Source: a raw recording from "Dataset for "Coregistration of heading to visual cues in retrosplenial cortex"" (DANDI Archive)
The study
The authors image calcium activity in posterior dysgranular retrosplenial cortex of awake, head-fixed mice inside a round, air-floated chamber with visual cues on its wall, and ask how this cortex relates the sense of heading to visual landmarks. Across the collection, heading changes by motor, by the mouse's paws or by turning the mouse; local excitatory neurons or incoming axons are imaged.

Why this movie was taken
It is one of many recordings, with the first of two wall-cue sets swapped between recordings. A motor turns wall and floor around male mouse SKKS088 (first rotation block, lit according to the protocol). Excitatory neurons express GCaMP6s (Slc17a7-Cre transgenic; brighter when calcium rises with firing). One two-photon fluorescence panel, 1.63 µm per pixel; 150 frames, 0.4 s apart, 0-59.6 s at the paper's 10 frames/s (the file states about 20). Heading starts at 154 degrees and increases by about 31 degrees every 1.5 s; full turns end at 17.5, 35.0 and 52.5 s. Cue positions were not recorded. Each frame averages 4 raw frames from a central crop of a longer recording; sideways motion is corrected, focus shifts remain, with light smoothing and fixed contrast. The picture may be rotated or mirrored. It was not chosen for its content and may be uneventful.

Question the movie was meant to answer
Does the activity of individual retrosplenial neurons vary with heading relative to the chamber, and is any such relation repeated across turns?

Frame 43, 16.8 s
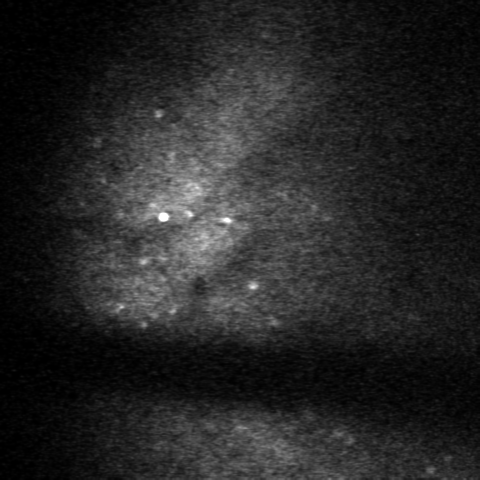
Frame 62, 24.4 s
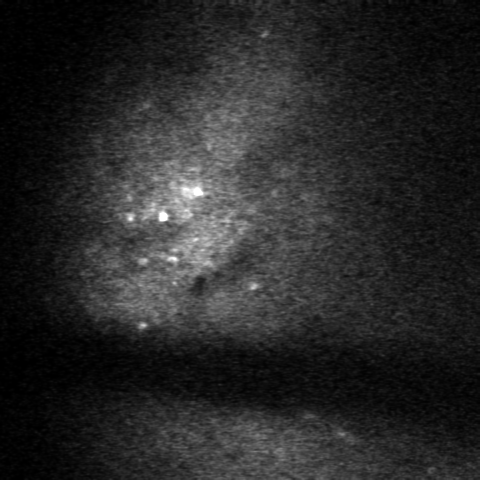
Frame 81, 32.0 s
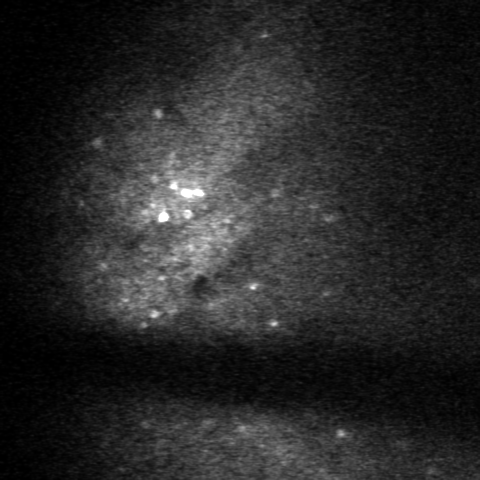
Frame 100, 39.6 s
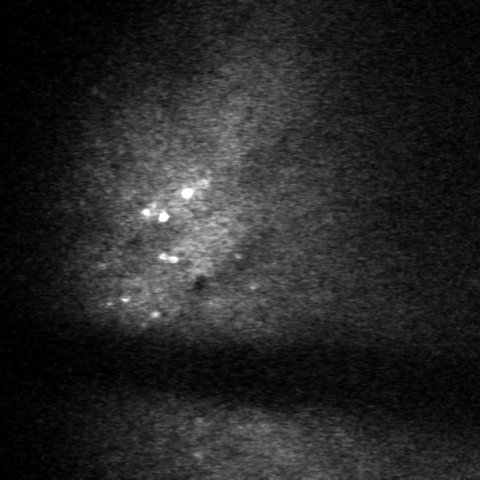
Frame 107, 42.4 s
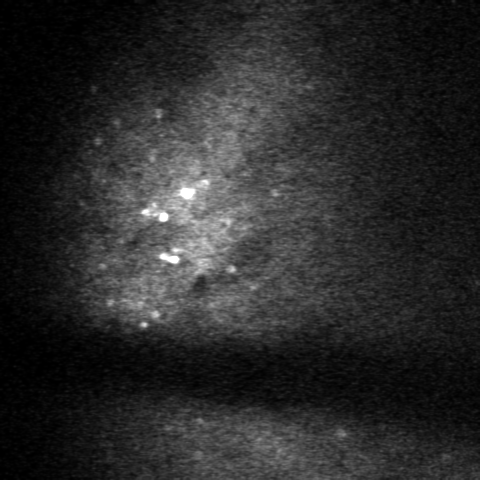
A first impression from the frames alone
One neuron is active near the same heading on all three turns. The frames show this soma rising at about 13.6, 30.0 and 47.6 s and peaking near 76-88 degrees each time. It is near background for most of the rest of each turn. Inference: it may prefer a heading or a wall cue, which would make it a rare stable unit in a population where most cells do not repeat. It is also faintly up around the shared event at 57-58 s, and a rotation-linked plane shift could carry it into view.

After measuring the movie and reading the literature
One neuron brightens at one heading each turn
In one minute of recording, 1 of 83 detected spots (a single retrosplenial neuron) lit up at nearly the same heading on all three turns of the chamber, as the source paper's "heading cells" do, but what appears to be the same neuron did not repeat in two other recordings of this mouse.

Some retrosplenial neurons fire when an animal faces one direction. Here a motor turned the lit chamber around a fixed mouse, and the first reader saw one soma brighten near one heading on each turn. The tests that would settle the cause (darkness, swapped cues, reversed rotation, more turns, a depth marker, behaviour) are not in the material. The one check of persistence came out against stable tuning.

The observation holds for 1 of 83 detected ROIs on 3 of 3 turns. The soma (274,323) lies on the upper edge of the dark band, not beyond it. It rises at half-maximum headings of 73, 66 and 60 degrees, peaks at 80-92, and fades over seconds. Its score of 0.91 exceeds a chance level corrected over all ROIs (p=0.003) and survives every ROI choice tried. No ROI passes a per-cell false-discovery test, this one included, and crude deconvolution lowers the score to 0.49. A fourth large rise, at about 255 degrees, joins a field-wide event.

Could imaging or processing produce it? Each frame is a single plane averaging four raw frames over 0.4 s; averaging only blurs timing and could not create three rises 17 s apart. Rigid correction leaves focus shifts, which could matter: texture gain and contrast repeat weakly with heading, and local texture predicts this cell unusually well (rank 3 of 83). Yet soma shape and position are constant, no other ROI rises at all three onsets, and after removing field signals the score is 0.60 (p=0.008). The one-minute excerpt matters most: three turns were chosen from a longer recording, and selection of a lucky stretch cannot be excluded.

Across the five other movies, 0 has an ROI repeating beyond chance, though injected tuning is readily found. Registration places an active soma at the target's position in 16005624; it fires irregularly (score 0.01), where full tuning would have scored 0.80. A less certain match in 16005623 also fails. Dates, cues and depth are unmatched.

Best account (about 62%): an ordinary heading- or cue-tuned neuron within this clip. Shared events at one motor angle (17%), focus (10%) and chance or rhythm (10%) remain. What is seen is repetition; what it represents is inferred.

The source paper already reports the class: 14.2% of neurons under controlled rotation, and a single-neuron example described in the Fig. 1G caption. Tetrodes elsewhere found 12%. Nothing new is established; the missing repeat is only a lead for the longer files.

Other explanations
1) A shared brain-state or movement event recurring near 55-75 deg (motor catch, paw slip): about 17%. FOR: a background component correlates 0.57-0.60 with the target and repeats with heading (0.74-0.82); texture prediction rank 3 of 83; the cell joins the 57 s event. AGAINST: mean ROI activity and neuropil do not repeat (p 0.46, 0.31); the component weakens with a wider margin (0.49, p=0.12). Behaviour untested.
2) Rotation-linked focus shift: about 10%. FOR: static-texture gain and contrast repeat with heading (0.51, 0.43; gain correlates 0.42 with the target). AGAINST: no other ROI rises at all three onsets, constant soma shape, slow calcium-like decay, residual still locked. Depth itself was not measured.
3) Non-directional bursts or a rhythm aligned by chance: about 10%. FOR: only three cycles, irregular firing of the registered soma in 16005624. AGAINST: p=0.003 under random phase; a simulated regular rhythm reaches 0.9 only at 17.5 s among 41 periods from 10 to 30.5 s. Onset spacing of 17.1-17.2 s leaves a near-matching rhythm open.
4) Neuropil contamination: about 1%; ring change 5 against 57.

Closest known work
Nearest: PMC10082791 (opened): same dataset and same class of cell, with more turns, deconvolution, dark and remapping controls. Nothing is new beyond it except the unexplained missing repeat in 2 of 2 matched recordings, which is not established as biology.
PMC10932540 (opened, passages): tetrodes in freely moving mice; 12% of RSC units are head-direction cells and tuning weakens in darkness. Real head movement, no imaging.
PMC7064342 (opened, passages): dysgranular RSC neurons anchored to landmarks in a virtual task; not heading.
PMC9761682 (abstract only): multidirectional RSC tuning in symmetric rooms in rats; this cell has one main lobe.
PMC6124005 (abstract only): RSC against postsubicular head-direction cells with landmarks in rats.
PMC13278330 (preprint, abstract only): drift of spatial tuning over days in mouse cortex including retrosplenial; not heading.

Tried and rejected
The first phase-correlation script failed and was redone with a self-test. Paired somata beyond the band (341,433; 350,440) were checked as alternative targets and do not repeat clearly by eye. Five other main-movie ROIs score above 0.5, several preferring 80-130 deg; like the target, none passes the per-cell false-discovery test. 180-degree double tuning in 16005623: none (half-turn correlation -0.06), in a weak signal near the crop edge. My earlier remark that three turns give low power was wrong for strong cells: injected tuning reaches 0.75 or more in 62-87% of ROIs.

